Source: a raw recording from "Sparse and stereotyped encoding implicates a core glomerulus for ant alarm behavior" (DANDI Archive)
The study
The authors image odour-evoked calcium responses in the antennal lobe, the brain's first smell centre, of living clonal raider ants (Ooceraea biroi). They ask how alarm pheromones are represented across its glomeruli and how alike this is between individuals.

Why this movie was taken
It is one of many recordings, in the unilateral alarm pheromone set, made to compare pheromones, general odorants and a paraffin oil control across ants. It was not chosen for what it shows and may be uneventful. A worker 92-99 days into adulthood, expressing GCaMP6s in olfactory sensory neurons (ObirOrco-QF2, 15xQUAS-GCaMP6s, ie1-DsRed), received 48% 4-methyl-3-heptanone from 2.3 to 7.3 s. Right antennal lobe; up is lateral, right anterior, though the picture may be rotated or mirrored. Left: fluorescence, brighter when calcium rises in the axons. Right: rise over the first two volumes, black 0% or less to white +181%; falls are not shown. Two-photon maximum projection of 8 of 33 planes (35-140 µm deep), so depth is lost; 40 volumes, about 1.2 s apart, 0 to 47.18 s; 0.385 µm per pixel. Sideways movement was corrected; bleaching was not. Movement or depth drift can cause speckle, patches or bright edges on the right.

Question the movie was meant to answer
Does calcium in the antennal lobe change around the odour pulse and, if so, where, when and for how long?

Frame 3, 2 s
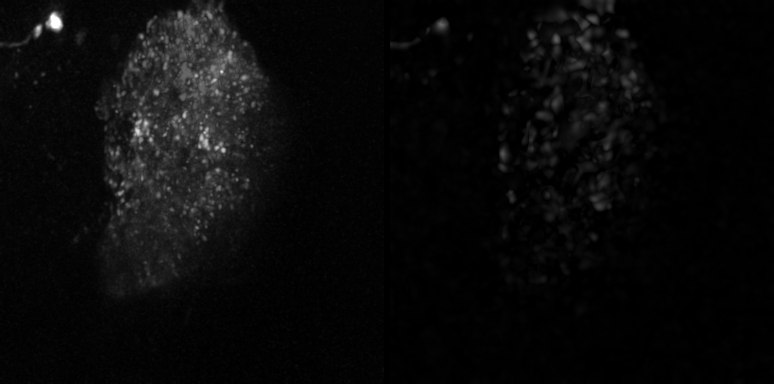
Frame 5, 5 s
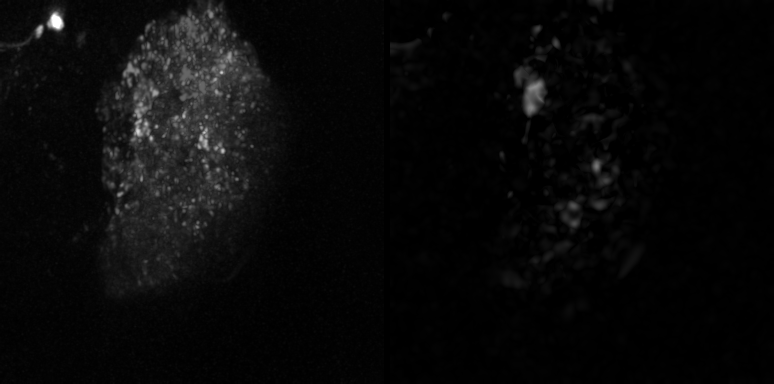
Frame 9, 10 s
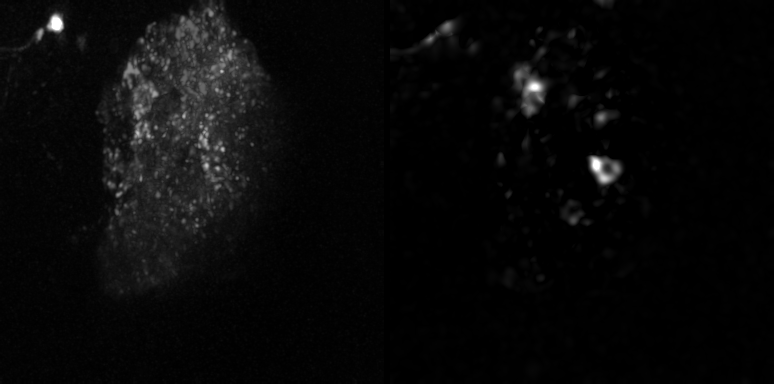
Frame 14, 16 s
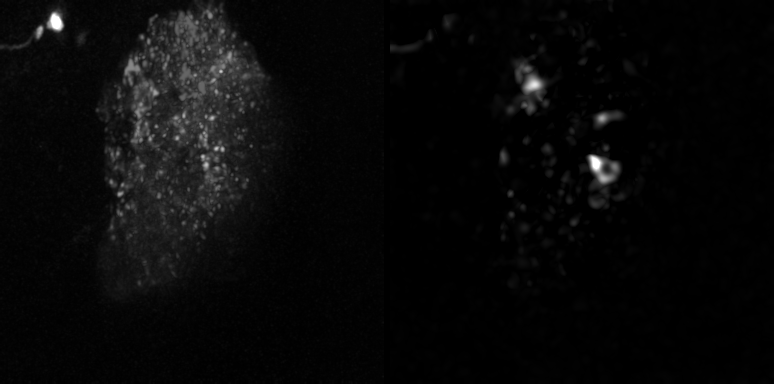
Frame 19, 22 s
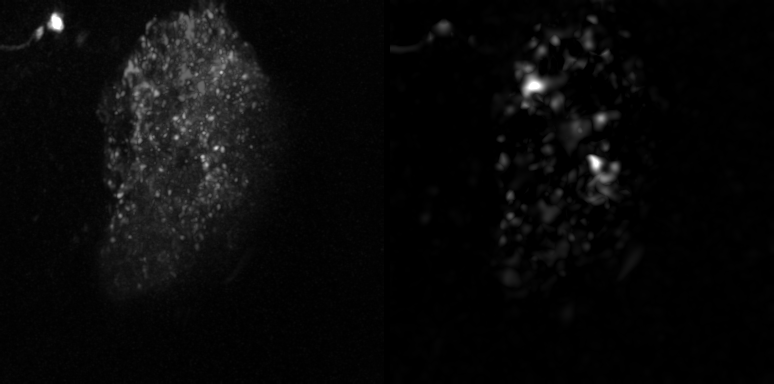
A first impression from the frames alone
Glomerular input keeps climbing after the pheromone stops and stays high about 10 s longer. The ring is strong by 6 s, peaks near 11 s according to the notes (valve closed at 7.3 s), is still bright at 18 s and declines only from about 19 s. GCaMP6s usually decays within a few seconds, so indicator lag alone is a poor explanation. Prolonged receptor activation, lingering ketone at 48%, slow presynaptic calcium clearance or reduced presynaptic inhibition could each sustain it. A sustained input could lengthen an alarm signal, but that is a guess. The ring stays stable while speckle and the outside body fluctuate between 7 and 18 s, which argues against depth movement as the main cause.

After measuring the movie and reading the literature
Alarm-smell signal lingers after odour valve closes
In an ant's smell centre, one cluster of nerve endings stays bright for about ten seconds after the alarm odour valve closes, in both trials of this ant, but the odour itself may arrive late and linger, so this need not be a property of the nerves.

What sustains this signal was not tested: no odour trace, single planes or concentration series are available. What is seen is that the sensory axons of a ring-shaped glomerulus stay bright after the nominal valve closure in 2 of 2 ketone trials of this ant. In the main movie the ring reaches half height at 6.0 s, 75% dF/F at 7.3 s, stays near 70-80% until about 16 s, and is at half by 27.8 s. Ring-sized areas elsewhere read 2%.

The rest of the description needs trimming. The climb is mostly one volume, frame 10: a fixed circle gives 77% at frame 7 and 79% over its neighbours, with no trend over frames 7-16. Only the partly clipped upper-left corner climbs; the remaining pixels fall to half by 23 s. The left panel shows a modest climb and a slower fall, but comes from the same planes. A maximum over eight planes cannot easily invent a ring where random areas stay at 2%, but by switching planes during depth drift it could stretch the tail and produce the corner's climb.

Across the four ketone movies, sites chosen on frames 6-8 alone are still at 80% of early level at 15.7-18 s in 14 of 19 cases, and 6 of 7 strong ones; 5 of 19 are not. Sites were not matched between ants. The ring site is nearly silent to 6-methyl-5-hepten-2-one, yet another site persists under that odour at 12%, so lasting signals are not special to this ketone or dose.

The plainest account is the stimulus. All 7 strong ketone sites start at 4.8-6.0 s, at least 2.5 s after nominal opening, and the laboratory's own Methods take frames 9-14 as the peak. A shifted pulse plus odour washing slowly off tubing and antenna, plus indicator lag, could fill the tail (inference). Against this, some weak ketone sites and one 6-methyl-5-hepten-2-one site cross threshold at 2.4 s, and ethylpyrazine signals start early, though at speckle level or in speckled movies. Sites also decay at different rates in one movie, which fits either receptors of different sensitivity or site-specific physiology.

The nearest paper opened, PMC11265976, is the group's follow-up; its captions indicate that such time courses, including three-month-old ants from this dataset, are plotted against the 5 s bar. The source paper could not be opened. Delivery-caused tails are described in moths (PMC11449909) and prolonged axonal calcium in Drosophila (PMC5960692). Left as new is only one ring's duration in one ant.

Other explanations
1. Receptor or axon persistence (slow OR-Orco deactivation, sensitisation, slow presynaptic calcium clearance): 25% as main cause, and compatible with the leading one. For: different decays in one movie; prolonged ORN responses in other insects. Against: nothing here separates it from odour left at the antenna.
2. Release from presynaptic inhibition or recurrent input: 5%. For: small rise after 7.3 s in the second trial. Against: no sign of inhibition was measured; delayed odour gives the same rise.
3. Depth drift, change of winning plane or clipping: 8% for most of the tail; about 50% for some contribution after 16-18 s, and it may explain the corner-only climb. For: centroid shift, corner clipping, growing speckle. Against: random areas stay at 2%, unclipped pixels persist too, and the repeat trial agrees; the ring does not significantly follow the outside body (rho 0.32, p 0.26) or speckle (rho 0.29, p 0.34), but n is about 14 and both are positive.
4. GCaMP6s lag alone: 7%. It adds a few seconds (established knowledge), too short for half-down at 23-28 s.

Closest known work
Nearest, opened: PMC11265976. Same species, line, odour, dose and rig; time series plotted; peak window after valve closure; slower decline of 3-hexanone in PGb of old ants. Differs: no claim of a lasting 4M3H response in passages read. Left as new: only a measured duration for one unidentified ring in one ant.
PMC11449909 (opened): moth and Drosophila ORN spikes; previously reported sustained moth pheromone responses judged an artefact of odour adsorbing to delivery tubing, with a residual sustained activity that may be physiological; cites prolonged discharge in locust, honeybee, cockroach. Differs: spikes, short precise pulses, no ants.
PMC5960692 (opened): Drosophila ORN axon calcium, PID-checked pulses; a median of 27% of responding glomeruli 'prolonged' past a 10 s odour. Differs: GCaMP1.3, other odours; positive responses in most glomeruli fell rapidly.
PMC2841603 (opened): Camponotus antennal lobe; some maxima after offset, slow return over several seconds. Differs: projection neurons, ratiometric dye, 1 s odour.
PMC13733831 (opened, abstract only): spontaneous pupal activity, not odour responses.

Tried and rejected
Clipping as cause of the persistence: unclipped pixels persist too, though they fall earlier. Bleaching: would lower, not raise; lobe mean falls about 8%. Duplicate frames: none. Link to outside body or speckle: positive, weak, not significant, small n. Climb throughout frames 7-16: not supported. My first claim that no 4M3H response precedes 4.8 s: narrowed to the 7 strong sites after a check. My first wording that the left panel is independent: withdrawn. Ethylpyrazine as a clean kinetic control: rejected for speckle. The 6-methyl-5-hepten-2-one late spot at (211,131) is probably the (213,117) patch after a 12-15 px shift, not the ring (inference). The printed result of a last frame-10 exclusion fit was cut off; a check values are used instead.

